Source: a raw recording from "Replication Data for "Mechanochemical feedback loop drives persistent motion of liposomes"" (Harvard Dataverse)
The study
A cell-free system. Purified E. coli MinD (an ATPase that binds membranes with ATP) and MinE (which stimulates its ATP hydrolysis and release) are combined with cell-sized liposomes on a negatively charged supported lipid bilayer and imaged by confocal microscopy.

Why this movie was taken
It is one of many recordings, often crops around single liposomes, varying buffer salts, lipid phase separation and the position of MinE's tag. Here MinE is His-tagged, the buffer has 0 mM MgCl2 and 100 mM KCl, and the liposome is phase-separated (DOPC/DOPG/DSPC/cholesterol). Panels, top to bottom: MinE (green), lipid dye (red), merge; these identities are inferred. The dye is in both bilayer and liposome; in the liposome it labels the disordered phase, so ordered domains are dark and a gap in the red outline need not be a hole. MinD is present but not shown. It appears to be a side view, bilayer below the liposome; whether it is a single section or a projection is not stated. 77 frames, 100 s apart, stamped 0 to 126.7 min; time of protein addition unknown. Scale bar 5 µm. Authors' rendered file, enlarged 4x, fixed gamma 0.85.
Question the movie was meant to answer (inferred): in this buffer, how are MinE and the labelled lipid phase distributed over time, and does the liposome's position, orientation or shape change or stay the same?

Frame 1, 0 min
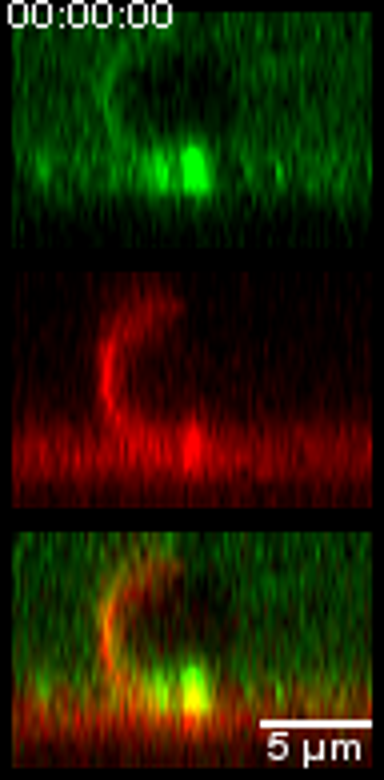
This is a reconstituted Min system: a phase-separated liposome rests on a negatively charged supported bilayer, with MinD and MinE in the surrounding solution. In other work, ATP-bound MinD dimerises and inserts amphipathic helices into anionic membrane. It recruits MinE, which triggers ATP hydrolysis and releases MinD, and repeated cycles can form waves or standing patterns. MinD's ATP cycle normally depends on Mg2+, but in a closely related assay the ATP itself still supplied 2.5 mM Mg2+ when MgCl2 was left out (PMC7986748). The proteins can therefore probably cycle here, and omitting MgCl2 may mainly weaken charge bridging and adhesion between the membranes.

At the start of the recording, the liposome's disordered phase forms a crescent along one flank, curving over the top and down to the bilayer. The opposite flank lacks dye but is probably closed by an ordered domain, because the MinE-poor lumen, about 5 µm wide, extends well beyond the crescent. MinE weakly coats the disordered flank, as expected if MinD prefers this fluid and probably DOPG-rich phase. MinE is most concentrated in a compact patch of two adjoining spots beneath the liposome; lipid dye is also brighter at the denser spot. This could be protein gathered at the contact between the membranes, or a small protein–lipid aggregate; MinD is not shown, so its share is unknown. Fainter MinE foci, mostly 1–2 µm apart, dot the rest of the bilayer. One frame cannot show whether the proteins are cycling.

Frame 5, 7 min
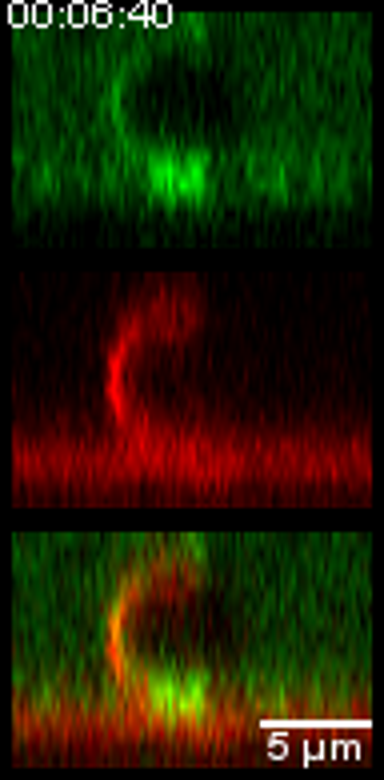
The liposome has begun to turn as well as shift. Nothing moves in the first 3 min; by 7 min the disordered crescent's upper edge has advanced about 0.8 µm toward the undyed side, while its flank has followed by only about 0.3 µm. Fixed MinE foci on the bilayer move 0.1 µm or less, so this is not stage drift. A roll toward the undyed side would move the top further than the flank in this way, though domain spreading could too. The weak MinE coat stays on the original dyed flank.

The MinE patch beneath the liposome loses its densest spot and settles into a more even zone about 2.5 µm wide. The matching lipid spot fades over the same frames, dimmer by 3–5 min and no longer a distinct peak by about 8 min, while the surrounding bilayer keeps its brightness, so bleaching alone is unlikely. A small protein–lipid aggregate has probably dispersed or drifted out of the imaged section. The MinE that remains has no matching lipid peak and stays under the liposome, which favours protein held where the two membranes face each other. MinE shows no travelling wave on the bilayer, though cycles shorter than the 100 s interval could be missed.

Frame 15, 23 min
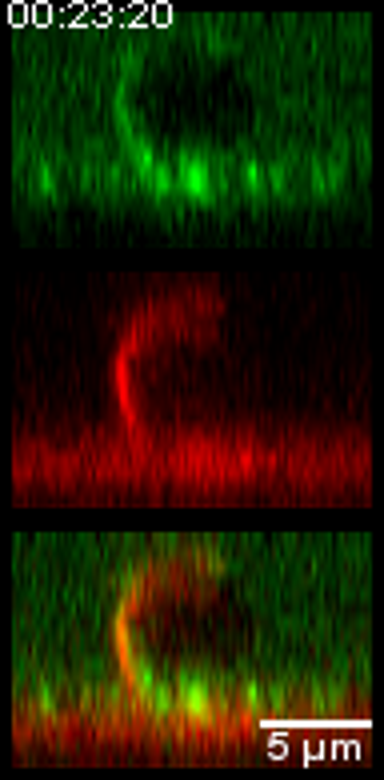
MinE under the liposome thins and redistributes while the foci on the surrounding bilayer become more distinct. Until about 15 min, MinE stays a compact zone under the liposome. It then weakens on the dyed-flank side, leaving a dominant spot roughly 1–1.5 µm wide with its far edge almost fixed, while weaker MinE lines the lower dyed flank. The foci elsewhere on the bilayer brighten without moving: they keep the places, mostly 1–2 µm apart, that they have held since 0 min. That fits a standing Min pattern cut in cross-section. In a companion recording in this buffer, seen from above, MinE forms a slowly changing mesh of similar spacing, and MinE-His is known to form stationary patterns with MinD (PMC8155659). Individual molecules could still exchange.

The liposome slides about 0.4 µm further toward its undyed side relative to those foci. The disordered phase's upper edge advances further, about 0.9 µm overall, overshooting at 17 min and then slipping back slightly. A roll toward the undyed side would do this, but domain spreading or rotation about the vertical axis could too. The lumen still excludes MinE, so the undyed membrane probably remains intact.

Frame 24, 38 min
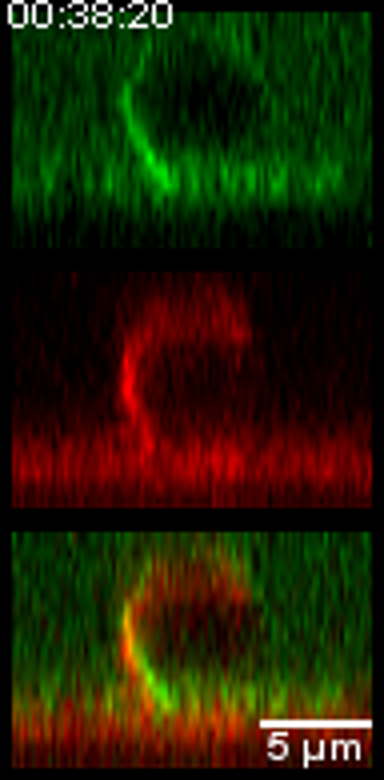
MinE's dense spot beneath the liposome fades steadily, and MinE now lines the lower disordered flank as a continuous band down to the bilayer. The spot still dominates at 23–27 min, is no brighter than the site at the base of the flank by about 32 min, and barely stands out at 38 min. The flank coat fluctuates but strengthens overall. MinE-binding sites, probably MinD on fluid anionic membrane, may have redistributed, but transfer from spot to flank is not shown. The bilayer foci dim slightly outside the flank but persist at the same places, as a standing pattern would; no travelling wave appears. MinE seems to sit inside the lower flank's lipid, but its bilayer signal also lies about 1.2 µm above the bilayer dye, so this reflects an axial channel offset, not entry into the lumen.

The disordered phase's upper edge advances about 1.5 µm toward the undyed side while its flank moves only about 0.3 µm. Movement comes mainly before 28 min and in the last step, which later frames must confirm. This strengthens the case for reorientation, such as a slow roll, though domain spreading remains possible.

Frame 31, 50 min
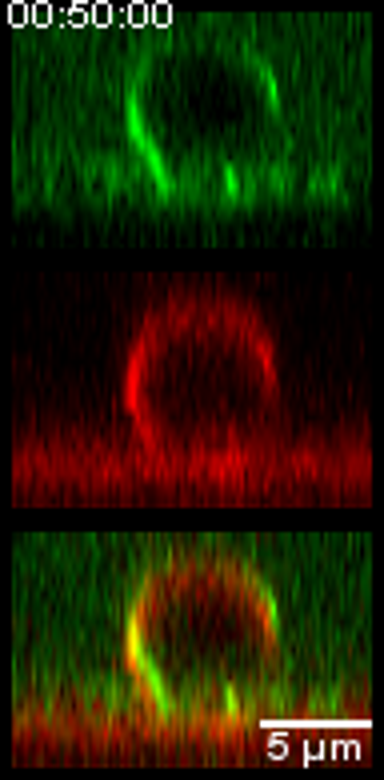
The liposome now exposes disordered membrane on both flanks. The disordered phase's edge advances only slightly until about 43 min, then moves roughly 2 µm over the shoulder and down the formerly undyed flank. MinE follows, lining this newly dyed membrane by 47 min and coating it clearly by 50 min, as expected if MinD–MinE binding favours the fluid phase.

The original flank stays dyed down to the bilayer and shifts only about 0.2 µm. A roll therefore fits only if the ordered domain is turning toward the underside, where bilayer signal hides the trailing edge. Rotation about the vertical axis or domain spreading could also lengthen the dyed arc. The rounded, MinE-poor lumen argues against rupture.

MinE lies inside the lipid on the lower original flank and slightly outside it on the upper opposite flank. An axial channel offset of about 1 µm explains both, since the two signals nearly coincide at the liposome's widest level; it gives no sign of MinE crossing the membrane. A new MinE focus beneath the liposome appears by 43 min and sharpens by 47–50 min at a lipid-bright spot already visible at 40–43 min, perhaps a contact site or small aggregate.

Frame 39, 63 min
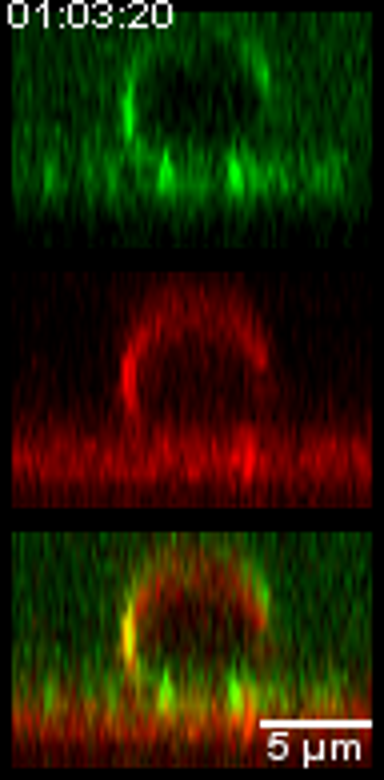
The liposome now carries its disordered phase as a nearly symmetric cap, while undyed, probably ordered membrane faces the bilayer. Dye withdraws from the base of the original flank by 52 min, leaving its lower edge roughly 1 µm higher, apart from a partial return at 60 min. The edge on the opposite flank only fluctuates. The emerging trailing edge is what a roll toward an ordered-side-down orientation predicts, but without further advance at the leading edge, domain reshaping or turning through the section remains possible.

MinE's continuous flank band separates into a shorter coat on the disordered membrane and a focus at its base, reconnecting briefly around 60 min. With the focus already beneath the liposome, this makes a pair about 3 µm apart, lasting to 63 min. They might be the cut rim of a membrane contact, a domain boundary, strands of a standing Min mesh on the bilayer, or separate clusters. Both foci shift by about 0.2 µm or less, and the original flank likewise stays put, so the orientation changes without net sliding. The nearby lipid spot jumps about 0.6 µm away from its MinE focus after 60 min, weakening the case for one shared aggregate.

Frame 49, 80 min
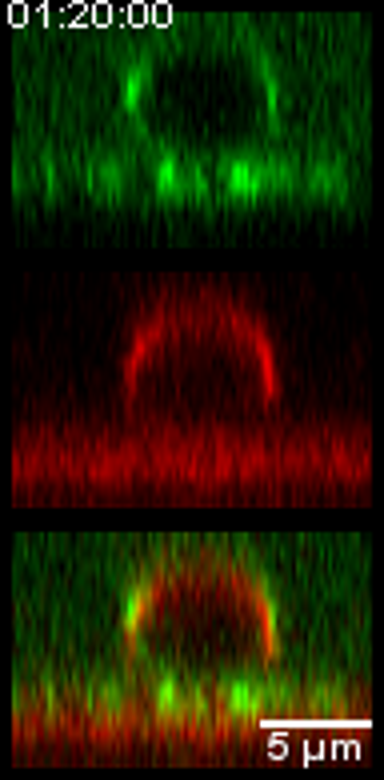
The liposome's disordered cap swings back toward the original flank and then tilts well over to the other side. By 65 min, disordered membrane again reaches down the original flank and curves under to the bilayer, where it stays until 72 min. By 75 min this edge has withdrawn about 2 µm while the opposite edge has advanced about 1 µm. By 80 min the cap leans toward the opposite flank. Opposed edge movements favour a roll over simple domain spreading. However, the downward extension at 65 min had no clear matching retreat, so rotation through the section may contribute. The liposome's centre moves little, suggesting reorientation in place.

MinE forms a continuous band on the lowered flank from 65 to 72 min, then returns to a separate flank coat and basal focus. That focus reappears near where the flank met the bilayer, consistent with a contact rim. Its partner persists after the nearby lipid spot fades, further weakening the shared-aggregate idea. Whether Min activity or thermal fluctuation drives the swing is unresolved.

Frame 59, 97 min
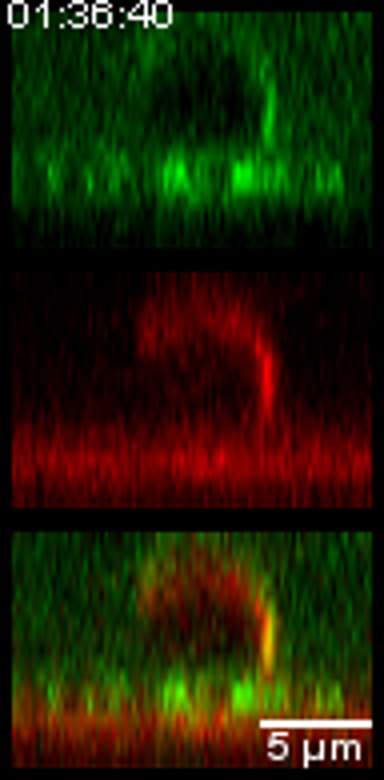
The liposome keeps turning the same way, carrying the disordered cap over toward the opposite flank. Little changes until about 85 min. The dye's edge on the original flank then climbs roughly 2.5 µm, in steps around 88–90 and 95 min, past the widest level and toward the top. The edge on the opposite flank descends by about 1 µm, nearly to the bilayer. The liposome's centre and the opposite flank hold their positions to about 0.1 µm, so this fits rolling in place. The unequal travel may mean some turning through the section, domain reshaping, or that bilayer signal hides the leading edge.

MinE follows the fluid phase: its coat retreats up the original flank and is almost lost there by 97 min, but stays clear on the lowered opposite flank. The two basal foci persist while the domain edges move, which weakens my suggestion that they mark a domain boundary and favours retention at a contact rim or in the bilayer's own Min pattern. The focus nearer the original flank creeps by roughly 0.4 µm toward its almost fixed partner, in the direction of the turn, while foci outside the liposome stay put. The continued turn alone cannot distinguish Min-driven motion from thermal wandering.

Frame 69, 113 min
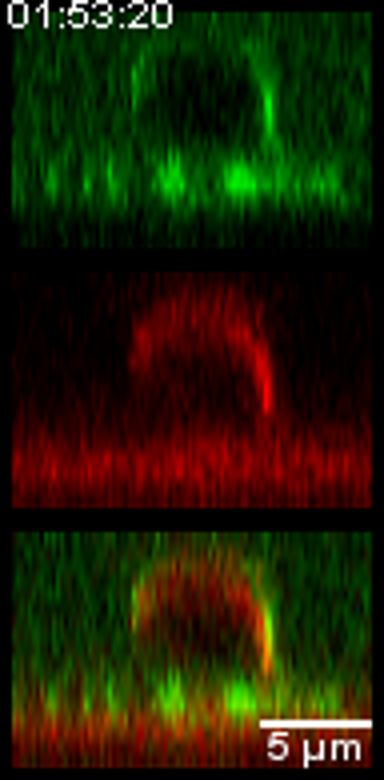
The disordered cap reaches its furthest tilt, holds near it, then tips part of the way back. By 98–100 min the opposite flank's dyed membrane reaches down to the bilayer and curves under, while the other edge stands high on the original side, only about 50° from the top. The lower edge stays near the bilayer through about 110 min, with the upper edge wavering. By 113 min the lower edge has lifted by roughly 0.5 µm and the edge on the original flank has descended by about 1–1.5 µm. These opposed movements, with the liposome's centre almost in place, support rolling; the unequal distances mean turning through the section or reshaping may still contribute.

MinE forms an almost continuous band down the lowered opposite flank at 98–102 min, joining the basal focus on that side. It separates from that focus as the flank lifts, and by 113 min a weak coat reappears on the original flank. Both basal foci persist about 3 µm apart, favouring retention at the contact or bilayer.

The hold resembles the one at 65–72 min, but that release carried the cap onward and this one partly reverses it. Sticking at the contact is possible; a repeated Min-driven cycle is not shown.

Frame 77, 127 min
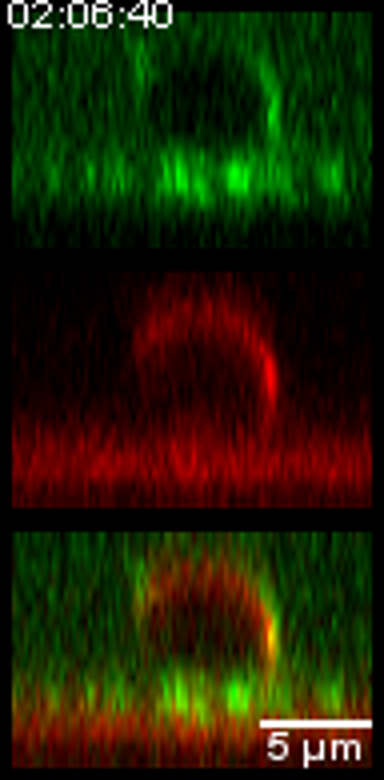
The liposome ends the recording wobbling in place, with its disordered cap still leaning toward the opposite flank. The cap's edge on the original flank rises by 117 min, dips by about 2 µm to 123 min, then climbs again; the lower edge on the opposite flank moves only about 0.5 µm. Before 117 min the two edges do not move in clear opposition, so domain-edge fluctuations or slight turning through the section could contribute. From 120 to 127 min they do: the cap tilts back toward the original flank by about 10–20° and then returns, as a small rocking would. No further long hold near the bilayer occurs, so sticking at the contact gains no support here.

MinE stays on the dyed opposite flank and only weakly on the original one. In the last two frames, MinE fills in between the two basal foci and the one nearer the original flank partly splits, while its partner barely moves. This suggests local redistribution within a retained pool. The foci outside the liposome keep their places, still without a travelling wave. MinE binds and the liposome reorients without added MgCl2, but without an ATP-free or Min-free control, this movie cannot show that ATP cycling drives the motion.

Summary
In other work, ATP-bound MinD binds anionic membrane and recruits MinE, which stimulates hydrolysis and release. Here MinE favours the liposome's disordered phase, probably through unseen MinD: in a related recording at 150 mM KCl, labelled MinD covers the same disordered crescent as the lipid dye. MinE also forms foci under the liposome and on the bilayer. At 0 min the disordered phase lines one flank (the original flank) and the top. Its upper edge starts advancing toward the other flank by 7 min, reaches it by about 50 min, and the phase forms a cap by 63 min. After a brief return down the original flank (65–72 min), the cap tilts over and by 97 min lies mainly on the opposite flank. It turns furthest at about 100 min, partly rocks back, and still leans that way at 127 min; MinE follows. No travelling MinE wave is resolved at 100 s intervals; the bilayer foci instead stay in place throughout.

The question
The movie partly answers it. MinE distribution is fairly clear: it coats the disordered flanks, follows them from one side (0, 23 min) to the other (97, 127 min), and stays low in the lumen. The liposome's top cannot be judged for MinE, because that channel sits about 1 µm higher and its top falls at the field edge. Under the liposome, a two-spot patch (0 min) gives way to two persistent foci about 3 µm apart (from about 50 min). Orientation clearly changes. Position shifts by only about 1 µm toward the initially undyed side, almost all before 45 min, and the lumen stays roughly round without visible rupture. A net roll in the direction of that shift fits best, but one side view cannot exclude turning through the section or domain reshaping. The movie cannot show what drives the motion, because MinD is unseen and ATP-free and Min-free controls are absent. No added MgCl2 need not mean no Mg2+: in a closely related assay, ATP still supplied 2.5 mM (PMC7986748).

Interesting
1. The disordered phase's leading edge turns by roughly 130° between 0 and 100 min, while the liposome moves only about 1 µm. Rolling without slip would carry this roughly 6 µm liposome about 7 µm, so it probably slips or pivots at the contact, especially after 45 min. Confidence is moderate. Three-dimensional imaging with a fixed surface marker, with and without ATP, would test this.

2. Two basal MinE foci persist about 3 µm apart while the domain edges move, though the one nearer the original flank creeps inward during 75–97 min. They could mark a contact rim, bilayer-bound clusters or strands of the bilayer's Min pattern. I am confident they persist, but not what they are. Bottom-view imaging would distinguish a ring from spots, and photobleaching would show whether their MinE exchanges.

3. MinE foci on the bilayer outside the liposome, mostly 1–2 µm apart, hold their places within about 0.4 µm for 127 min. They are probably cuts through a standing Min mesh: a companion recording in this buffer, seen from above, shows a slowly changing MinE network of similar spacing, and stationary patterns are known for MinD with MinE-His (PMC8155659). Confidence is moderate. Top-view imaging of this field would test it, and removing ATP would show whether the pattern needs cycling.

